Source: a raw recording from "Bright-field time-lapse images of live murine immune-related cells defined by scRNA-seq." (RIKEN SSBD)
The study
Single live mouse cells were filmed in bright field, then isolated by an automated cell picker and profiled by single-cell RNA sequencing, which gave each cell its type. One set covers three cell lines (T cell, leukemia, hematopoietic progenitor); the other covers primary blood CD4+ T, CD8+ T and B cells.

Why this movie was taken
It is one of many single-cell recordings in a collection pairing label-free images with sequencing-defined cell types. This cell was assigned to the T cell line; the three lines were apparently imaged as a mixture (inferred from the file name). Greyscale transmitted light, Nikon Ti2-E inverted microscope, 20x objective, one focal plane; brightness is optical contrast and depends on focus, not a reporter. 30 frames, 1 min apart, 0 to 29 min. The field is 32 x 32 µm, enlarged 4x from 100 x 100 px (0.08 µm per pixel as shown; true sampling 0.32 µm), with fixed contrast. The crop appears re-centred on the cell in each frame, so travel across the dish cannot be read. No treatment or control is recorded; medium, temperature and substrate are unknown.

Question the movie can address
What do the outline, size and internal bright-field texture of this cell look like over 29 min, and do they change?

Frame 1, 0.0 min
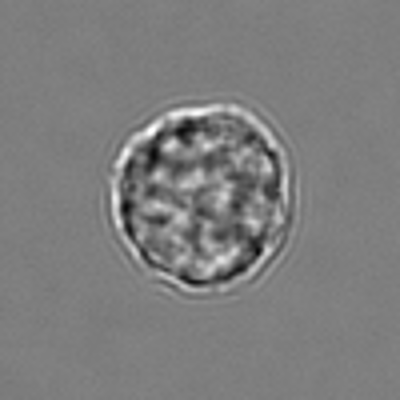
This is a single cell from a mouse T cell line, a lymphocyte that grows in suspension. A thin actin cortex under its plasma membrane, tensed by myosin, pulls an unattached cell toward a sphere, while ezrin-family proteins tie membrane to cortex and hold surface folds and microvilli. In lymphoid cells generally, a large nucleus fills most of the volume, with mitochondria, vesicles and ribosome-rich cytoplasm packed around it. Nothing is labelled, so contrast comes from refractive-index differences and focus, and no organelle can be assigned with confidence.

At the start the cell is rounded and apparently intact. It measures about 14 to 15 µm across, much larger than a resting blood T cell (roughly 6 to 8 µm in other work), as expected for a growing, cycling line. Its edge is sharp and continuous but slightly faceted and scalloped, which probably reflects local cortical unevenness or folded membrane. It has no leading edge, uropod or large bleb, so it is not visibly polarised for crawling. The coarse mottling throughout fits dense organelles overlying nuclear texture; no cleavage furrow is present, though cell-cycle stage cannot be read.

The recording tests whether this shape, size and texture hold over 29 minutes without a recorded stimulus.

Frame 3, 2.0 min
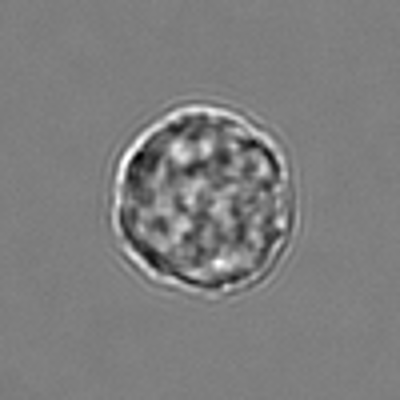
The T cell holds its overall rounded shape and size, about 14 to 15 µm, while its surface rearranges on a scale of a minute. The scalloped margin on one flank has smoothed into a gentle arc, and a shallow flattening has appeared on the opposite shoulder. One side of the rim now looks thinner and beaded. Small, shifting facets without net spreading suggest local changes in cortical tension or membrane folding. In other cells cortical actin turns over within tens of seconds, so such remodelling is plausible at this speed.

Inside, the mottling changes more slowly than the margin. Most of the pattern carries over from 0 to 1 min, and over half of its structure can still be recognised at 2 min in the same orientation, so the cell has not rolled noticeably in the plane of view. Organelles probably jostle and creep past one another, perhaps along microtubules, although slight tilt or a focus shift could also alter individual patches. The cell shows no sustained protrusion, bleb or furrow, so it still gives no sign of polarising or dividing.

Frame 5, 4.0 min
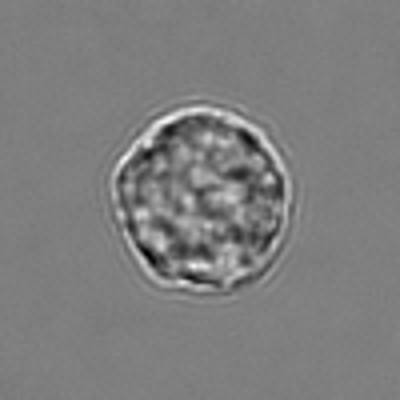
The T cell keeps reshaping its margin locally while its overall size stays near 14 µm, which fits cortical tension or membrane folding that varies from place to place. The thin, beaded flank is reduced to one main bead by 3 min and is nearly smooth by 4 min. The opposite shoulder now has a shallow dent beside a blunt corner. Because these facets come and go without net advance, they look like surface remodelling and not the start of a leading edge.

Some features last longer: the dense band under one flank, a dark patch just inside it and a small pucker at the nearby margin can all be followed from 2 to 4 min, the pucker deepening slightly. Their stable positions make large rolling less likely over this interval, though slight tilt or focus drift remains possible. The central mottling still reshuffles between frames, so organelles probably move there while some peripheral material stays put. The small pucker is local and does not amount to a cleavage furrow.

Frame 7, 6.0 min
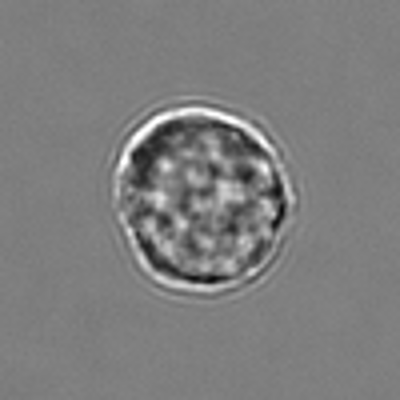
The T cell smooths its larger surface irregularities, as expected if local cortical tension evens out or folded membrane flattens, but it does not become rounder overall. The small pucker opens into a shallow step in the rim by 5 min and is sealed by 6 min, so it was a transient fold or local pinch, which further argues against a furrow. The shoulder dent and its blunt corner persist at 5 min, then give way to a continuous arc by 6 min. Just below that arc the flank is flattened and its rim thin, so the body is slightly oval, about 6% longer than wide. A small point also appears on the opposite flank, so remodelling continues elsewhere. Size stays near 14 to 15 µm, giving no hint of net swelling or shrinkage.

Inside, a dark patch under one shoulder can be followed from 4 to 6 min, while much of the finer mottling changes. Some dense material is therefore held in place or moves slowly as neighbouring organelles jostle. The broader dark zone beneath the rounded-out shoulder could be cytoplasm redistributing there, but the rim also brightens nearby, so slight tilt or a focus shift may contribute.

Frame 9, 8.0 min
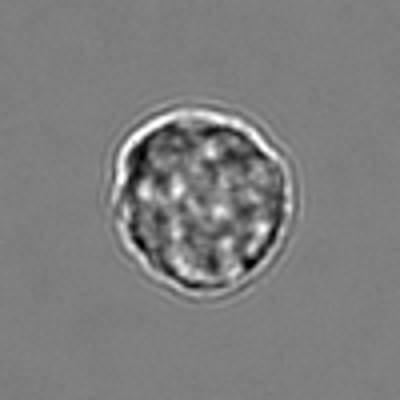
The T cell keeps a smooth margin for another minute, then roughens it. At 7 min the upper side carries a few long, nearly straight facets, but the lower half is a clean, continuous arc over a dense band, and fine surface irregularity is at its lowest so far. By 8 min a shallow dent with a blunt corner marks one shoulder, and the rim on the opposite flank steps at a small notch, as if a membrane fold overlaps there. The earlier point no longer stands out. Size stays near 14 to 15 µm, so this looks like redistribution of membrane and cortical tension without a detectable size change, and no protrusion grows.

Inside, the broad dark zone under the rounded shoulder lasts through 7 min, then narrows to a thin band against the rim. The dense band on the far side breaks into segments, and distinct bright spots appear in the interior. This is a larger change than in earlier minutes, so the peripheral material is less fixed than it seemed. Organelles may be shifting along the cortex, but the crisper spots could equally reflect a small focus change or tilt.

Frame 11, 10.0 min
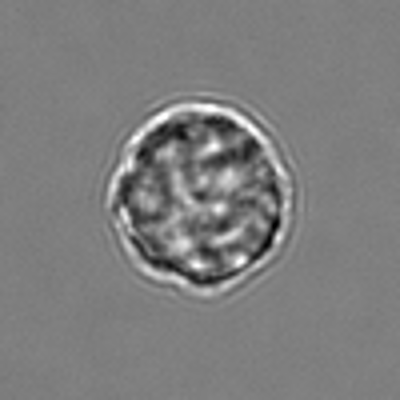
The T cell now concentrates its surface remodelling on one flank. The small notch there persists from 8 to 10 min, and by 10 min the rim on its two sides overlaps more clearly, fitting the membrane fold suggested earlier. A shallow indentation appears nearby at 9 min and deepens by 10 min, leaving a low bulge between the two. A thin, clearer margin separates this bulge from the dense contents, so it could be a shallow bleb or fold where membrane lifts slightly off locally weakened cortex; tilt could give a similar double edge. The opposite shoulder dent has smoothed by 9 min. Size stays near 14 to 15 µm, and the indentation is one-sided, so neither growth nor a furrow is evident.

Inside, a central bright spot and another nearer the margin keep their places throughout, while neighbouring patches merge or elongate. The interior is therefore not wholly reshuffled each minute, and large rolling is unlikely over this interval.

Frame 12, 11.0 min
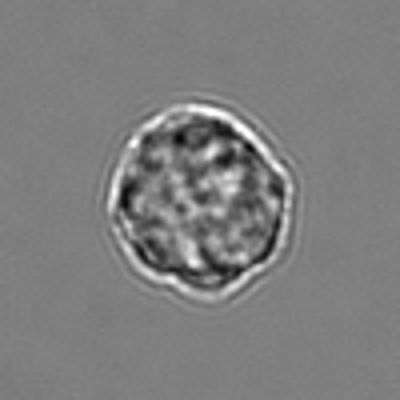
The T cell shows a low, bleb-like cap just beyond the indentation seen at 10 min, made mainly by its contents drawing back and by dents sharpening at its edges. The margin here already stood about 0.5 µm proud at 10 min and advances by only about 0.1 µm, while a second shallow dent on the far side marks it off as a cap about 7 µm wide. At 10 min dense material lay directly beneath the rim; now a dark line separates the main contents from a small paler zone. During bleb growth in other cells, membrane leaves the cortex and actin-free cytoplasm flows in within tens of seconds (PMC9337749). The paler zone would fit, but so small an advance fits a fold seen edge-on nearly as well.

Elsewhere, one flank flattens and ends in a blunt corner, while the step higher on the opposite flank smooths out, so cortical remodelling is no longer concentrated on one side. Size is still near 14 to 15 µm. The dents flank a small cap, not the cell's equator, so they do not suggest cleavage.

Inside, the central bright spot dims but stays nearly in place, while a bright streak nearby disappears, suggesting local organelle movement or a focus change more than large rolling.

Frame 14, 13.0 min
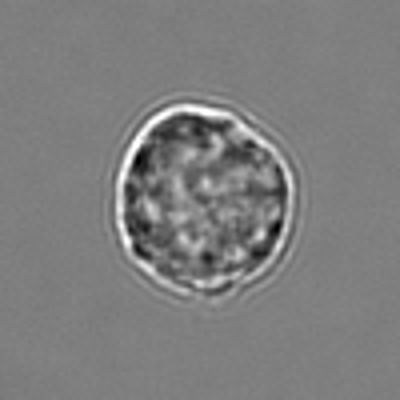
The T cell keeps its cap through 12 min, then the cap's rim fades by 13 min without clearly moving inward. At 12 min the pole is at its most prominent, about 0.7 µm proud, and the body at its most elongated, about 8% longer than wide along that direction, while a bright lens forms beneath the rim. At 13 min this inner bright line is the more conspicuous edge, but a faint outer line still runs at about the cap's former limit, and the neighbouring rims end on either side of it. In other cells, a bleb expands for about 10 to 30 s and is pulled back over 1 to 2 min by a reassembled cortex (PMC4632591). Here the lasting outer line argues against full retraction; membrane held off the contents, or a fold tilting out of focus, fits better. The cap did not grow into a larger protrusion.

Both flanks round out, while a new blunt corner with a shallow dent appears on one shoulder at 12 min and persists, a paler strip lying beneath it by 13 min. Size stays near 14 to 15 µm, so local cortical remodelling has shifted again without net change.

Inside, the central bright spot stays put and the dense band near the cap persists, arguing against large rolling. The mottling between them softens, probably through organelle movement or slight defocus.

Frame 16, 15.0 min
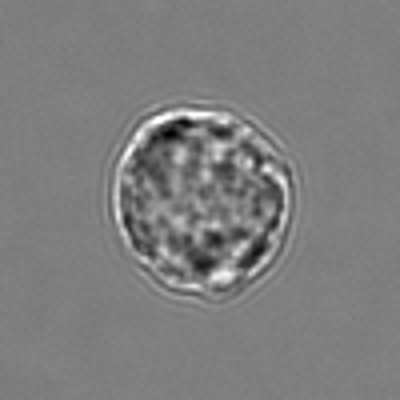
The T cell now loosens its surface along the shoulder that had the blunt corner. The paler strip there lengthens by 14 min, and by 15 min the bright rim gives way to a faint outer line, with dense contents set slightly back from it over 6 to 7 µm. The neighbouring flank's rim curls inward where the two meet. Membrane lifting off a weakened cortex, with organelle-poor cytoplasm beneath, would look like this, as would a fold seen edge-on. The whole rim also thins at 15 min, so slight defocus may exaggerate the gap.

The old cap is still outlined faintly at 14 min, outside a bright patch. By 15 min its rim overlap is less distinct, leaving a low, pale-edged bump, so this part of the surface has stayed detached or folded rather than being drawn back in. Dense material builds up under the opposite shoulder from 14 to 15 min, while the dense band beside the bump persists, so contents probably shift locally without large rolling. Size stays near 14 to 15 µm, and neither site becomes a sustained protrusion.

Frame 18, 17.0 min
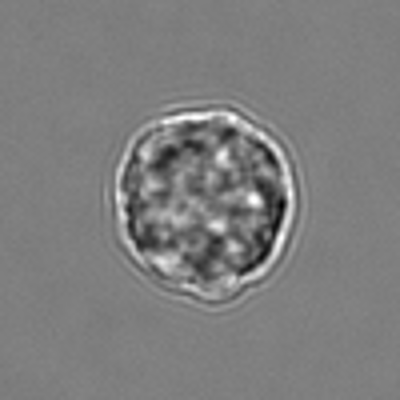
The T cell closes the loosened shoulder within a minute, and its old bump becomes sharply outlined again. By 16 min a continuous bright rim replaces the faint line on the shoulder, with dense material close beneath and one pale streak meeting the rim where it had curled inward; by 17 min the streak fades. A cortex reassembling under lifted membrane, or a fold flattening, would fit.

The bump remains low and faint-edged at 16 min, then by 17 min stands out as a pale cap about 4 µm wide with a clear rim and a dent on each side, its outer limit still close to where the faint line had been. Dense contents stop short of it, consistent with an organelle-poor bleb. A bulge lasting this long outlives the one- to two-minute retraction typical of blebs in other cells, so a lasting fold or persistently weak cortical patch coming back into focus is more likely than a fresh bleb.

On the opposite shoulder, dense material now sits deeper, behind a paler strip and thinner rim. Two interior bright spots hold position from 16 to 17 min, arguing against large rolling, though slight tilt remains possible. The main body stays about 14 µm wide.

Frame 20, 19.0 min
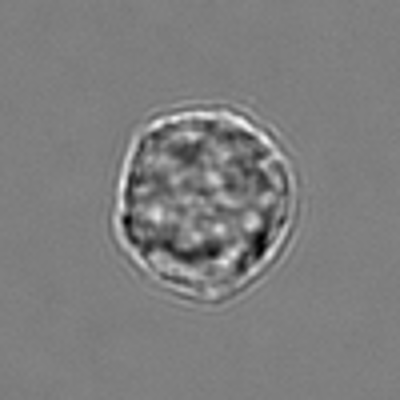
The T cell moves its surface loosening to a new site while its old cap broadens. By 18 min the dents beside the cap have flattened, leaving a blunt point. By 19 min a dark arc lies about 2 to 3 µm inside the rim there, behind a paler zone extending along the neighbouring flank. The pole itself still stands about 0.6 µm proud, so the bump is spreading sideways and not being pulled back, though a fold or slight tilt could look similar.

On the adjacent flank the rim fades into a thin corner at 18 min, then forms a faint-rimmed bulge about 5 µm wide by 19 min, its upper edge hooked inward. Most of the rim is dimmer at 18 min, so a focus change probably adds to the fading, but the hook at 19 min is local. The dense band that lined this flank shortens and is left mainly below the bulge, as expected if membrane lifted off weakened cortex ahead of the organelles. A pinch on the far flank at 18 min smooths within a minute.

One interior bright spot stays put while others fade or appear, arguing against large rolling. Size remains 14 to 15 µm, with no sustained polarity or furrow.

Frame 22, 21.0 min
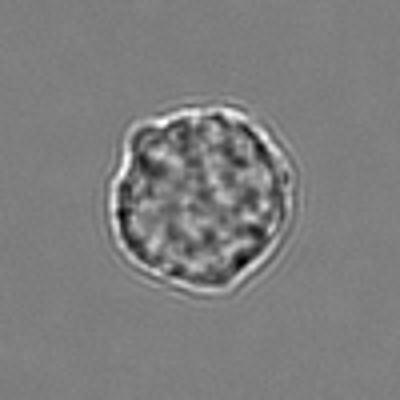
The T cell fills its old cap with contents while a dent beside another shoulder carves out a new knob. At 20 min the dark arc still sets the cap apart, but bright patches now lie in the paler zone beyond it. By 21 min the arc is gone and mottled contents reach the rim, although the margin there stays almost as far out as before. Organelles entering a former bleb would look like this, with the membrane re-anchored farther out, though tilt or refocusing could also erase the arc.

On the neighbouring flank, the hooked bulge flattens to a corner by 20 min. By 21 min a thin outer rim runs beside a dark inner line, so the membrane there may still be loosely held or folded. The other shoulder, already a blunt corner, becomes faint-rimmed at 20 min and a knob 4 to 5 µm wide at 21 min. In that last minute the flank below it sinks by about 0.2 µm while the knob's tip hardly advances, so the knob owes more to the neighbouring dents than to outward growth. Buckling of the surface, or local contraction beside a weaker cortical patch, could produce it.

Most interior spots change, but dense material along the flank beside the new knob persists. Size stays near 14 to 15 µm, with no lasting polarity.

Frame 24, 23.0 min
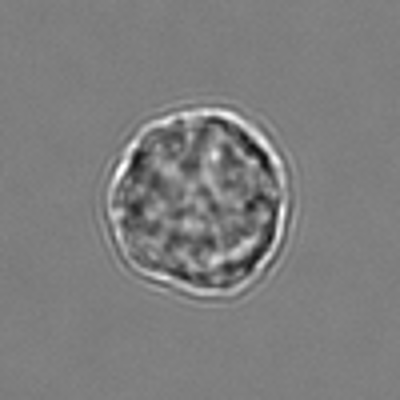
The T cell takes in its new knob and smooths its margin, closing loosened surface on both flanks by 23 min. At 22 min the knob has already shrunk to a broken-rimmed corner over a dark, curved band. Just beyond it, the neighbouring flank loosens, with a faint rim and dense contents set back. By 23 min a nearly continuous arc covers both sites, leaving only a small bright gap in the rim. Actomyosin rebuilding under the membrane would fit these one- to two-minute changes, as would folds flattening or tilting out of view. Only the small irregularities are lost: the pole that carried the old cap remains a blunt corner, so the body is smoother but not closer to a circle.

On the opposite flank, the double edge lasts through 22 min and then becomes a single bright rim. Nearby, a compact dense patch stretches into a long band along the margin, with a bright streak parallel to it, so organelles probably spread beneath a re-anchored cortex, though slight tilt could contribute. Part of the central pattern carries over each minute, the rest changing. Size remains about 14 to 15 µm.

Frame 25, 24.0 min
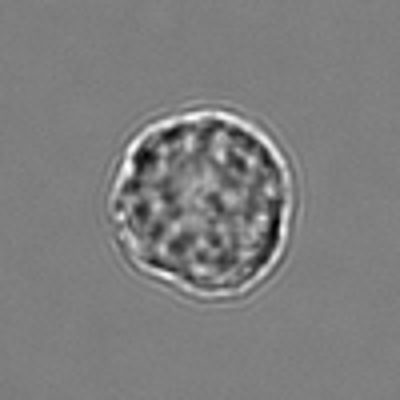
The T cell loosens its surface again where a small bright gap had remained in the rim at 23 min, so that shoulder had not fully closed and the smooth margin was short-lived. Over about 4 µm, the single rim breaks into beads and a faint outer line, with a second bright line set inside it. Membrane coming off a patch of weak cortex would look like this, as would overlapping folds. Nothing bulges outward yet. The next flank round flattens into a shallow dip, while the rest of the margin stays smooth and continuous, so the change is local.

Inside, the long dense band that had spread under the far shoulder persists as a continuous strip about 5 µm long pressed close against the bright rim, as expected where cortex and contents stay well anchored, while the bright streak beside it disappears. Dense patches also grow beneath the rim next to the loosened shoulder. Organelles probably redistribute along the cortex, though a small focus change could alter their contrast. Much of the rest of the mottling is replaced in this minute. Size remains about 14 to 15 µm.

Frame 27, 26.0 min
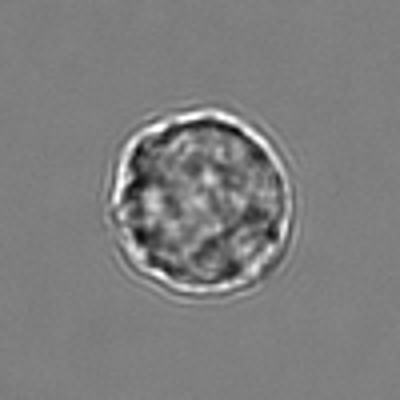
The T cell partly closes its loosened shoulder while loosening the opposite lower flank. By 25 min the beaded shoulder has become a thicker, uneven rim with a small point. By 26 min one side is a smooth, bright edge ending in a step, with a paler strip beyond it. Membrane re-anchoring up to that step would fit, as would overlapping folds. The nearby dip sharpens at 25 min, then becomes shallower.

On the opposite flank, the dense band shortens and separates from the rim at 25 min. By 26 min the rim there breaks into an inner bright edge and a faint outer line over about 4 µm, while a dark line about 5 to 6 µm long crosses the cytoplasm behind it, bordering a paler zone. Organelles may be drawing back from weakly held membrane, though tilt or focus could create this boundary.

Dense material forms a longer crescent beneath the upper margin. A bright patch near the first shoulder holds position from 25 to 26 min, arguing against large rolling. Size remains about 14 µm, without a furrow or sustained protrusion.

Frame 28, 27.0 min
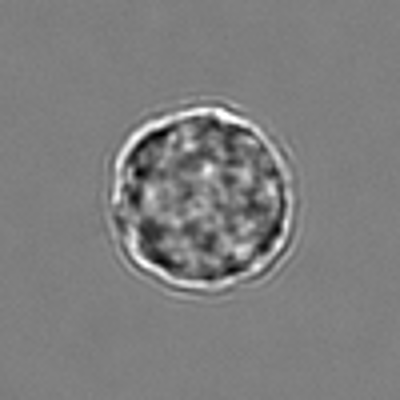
The T cell largely closes its lower flank again, while the first shoulder stays loosened. On the lower flank, the split rim becomes a nearly continuous bright edge with dense patches close beneath it, and the long dark line behind it breaks into separate spots. A cortex rebuilding under the membrane, with organelles moving back toward it, would fit. A line lost in one minute could also have been a focus or tilt effect, so that boundary was probably not a lasting structure.

At the first shoulder, the rim still stops at the step, and a faint gap of about 3 µm now separates it from an edge that curves inward, so re-anchoring there remains incomplete. At the top, a small new step suggests a membrane fold or local buckling, and the long dense crescent beneath it breaks up, leaving a shorter band along the neighbouring shoulder.

The central bright spot and the patch near the first shoulder hold nearly in place, arguing against large rolling. Size stays about 14 µm.

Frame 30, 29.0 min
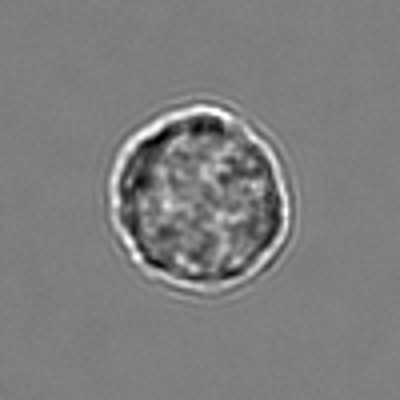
The T cell re-anchors its first shoulder but loosens its surface near the top. At 28 min that shoulder still has a short faint gap, and a thin double line runs along the adjoining flank, like membrane held just off the cortex or a fold seen edge-on. By 29 min one continuous rim spans both, leaving only a bright bead below. The top step smooths at 28 min, then the rim thins beside it as the neighbouring flank flattens.

Dense material extends into a band beneath the upper margin and closed flank by 29 min, ending abruptly at the thinned rim, around finer, paler mottling. Organelles crowded around a large nucleus could look like this, but a focus change could also soften the centre.

Over 29 minutes, local remodelling thus recurs at shifting sites while the cell stays about 14 to 15 µm across, without sustained polarity, spreading or a furrow. Bright field alone cannot separate blebbing from folding.

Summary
This cell from a mouse T cell line behaves as a free, rounded lymphocyte. In such cells, a contractile actomyosin cortex generally opposes internal pressure while membrane folds provide spare surface. The cell stayed about 14.6 µm across (14.3 to 14.9 µm) while its margin changed from minute to minute. Early facets and a small pucker (3 to 5 min) gave way to a smoother but slightly oval outline at 6 to 7 min, and dents returned by 8 min. One pole then carried a low, bleb-like cap, most prominent at 12 min. Its rim faded at 13 to 16 min, although a faint outer line stayed near its former limit, sharpened again at 17 min, and mottled contents reached it by 21 min. A separate knob was set off by neighbouring dents at 21 min and smoothed away by 23 min. From 24 to 29 min, loosened rim opened and closed at shifting sites. Locally weakened and rebuilt cortex could explain this, as could folding or tilt. The mottling kept about 60% of its pattern from one minute to the next and little after five, without noticeable rotation in the plane of view, so organelles probably moved. No lasting polarity, spreading or furrow appeared.

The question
The outline stays rounded, never more than about 8% longer than wide, but is remodelled locally throughout: compare 0, 8, 12, 23 and 29 min, with the clearest bulges at 11 to 12, 17 and 21 min. Most of these stand out by less than 1 µm. Size shows no evident trend; small volume changes would be missed in one focal plane. The internal texture turns over within a few minutes, and dense material beneath the rim repeatedly shifts. The movie answers clearly for overall shape and approximate diameter, but only partly for texture, because focus and slight tilt also alter it. It cannot identify organelles or show travel across the dish. Shape alone is unlikely to mark the cell type: another cell of this line in the collection is deeply lobed, about 18 by 13 µm, while a progenitor-line cell is also rounded and faceted.

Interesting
1. The cap kept nearly the same outer limit from 11 to 17 min while its rim faded and sharpened, then apparently filled with contents (20 to 21 min). Blebs in other cells expand in 10 to 30 s and retract in 1 to 2 min (PMC4632591), so a lasting fold or weak cortical patch is more likely than two separate blebs. Confidence is moderate for persistence, low for mechanism. Membrane and F-actin reporters filmed every few seconds in several planes, with and without a myosin inhibitor, would test it.

2. The interior mottling looks coarse at 0 and 8 to 10 min and finer at 15, 23 and 29 min, with a dense band around much of a paler centre at 29 min. The coarseness goes up and down instead of following a steady trend, and the difference is near the resolution limit. Organelles may have redistributed around a large nucleus. Confidence is low because focus could do this. Z-stacks with nuclear and mitochondrial dyes would test it.

3. The margin lost its small irregularities at 6 to 7 and again at 23 min without the whole cell becoming rounder, then roughened within one or two minutes. This suits independent local changes that briefly cancel better than a rise in whole-cell cortical tension. Confidence is low with two episodes. Longer, faster recordings of many cells, with contour analysis and a myosin reporter, could distinguish these.

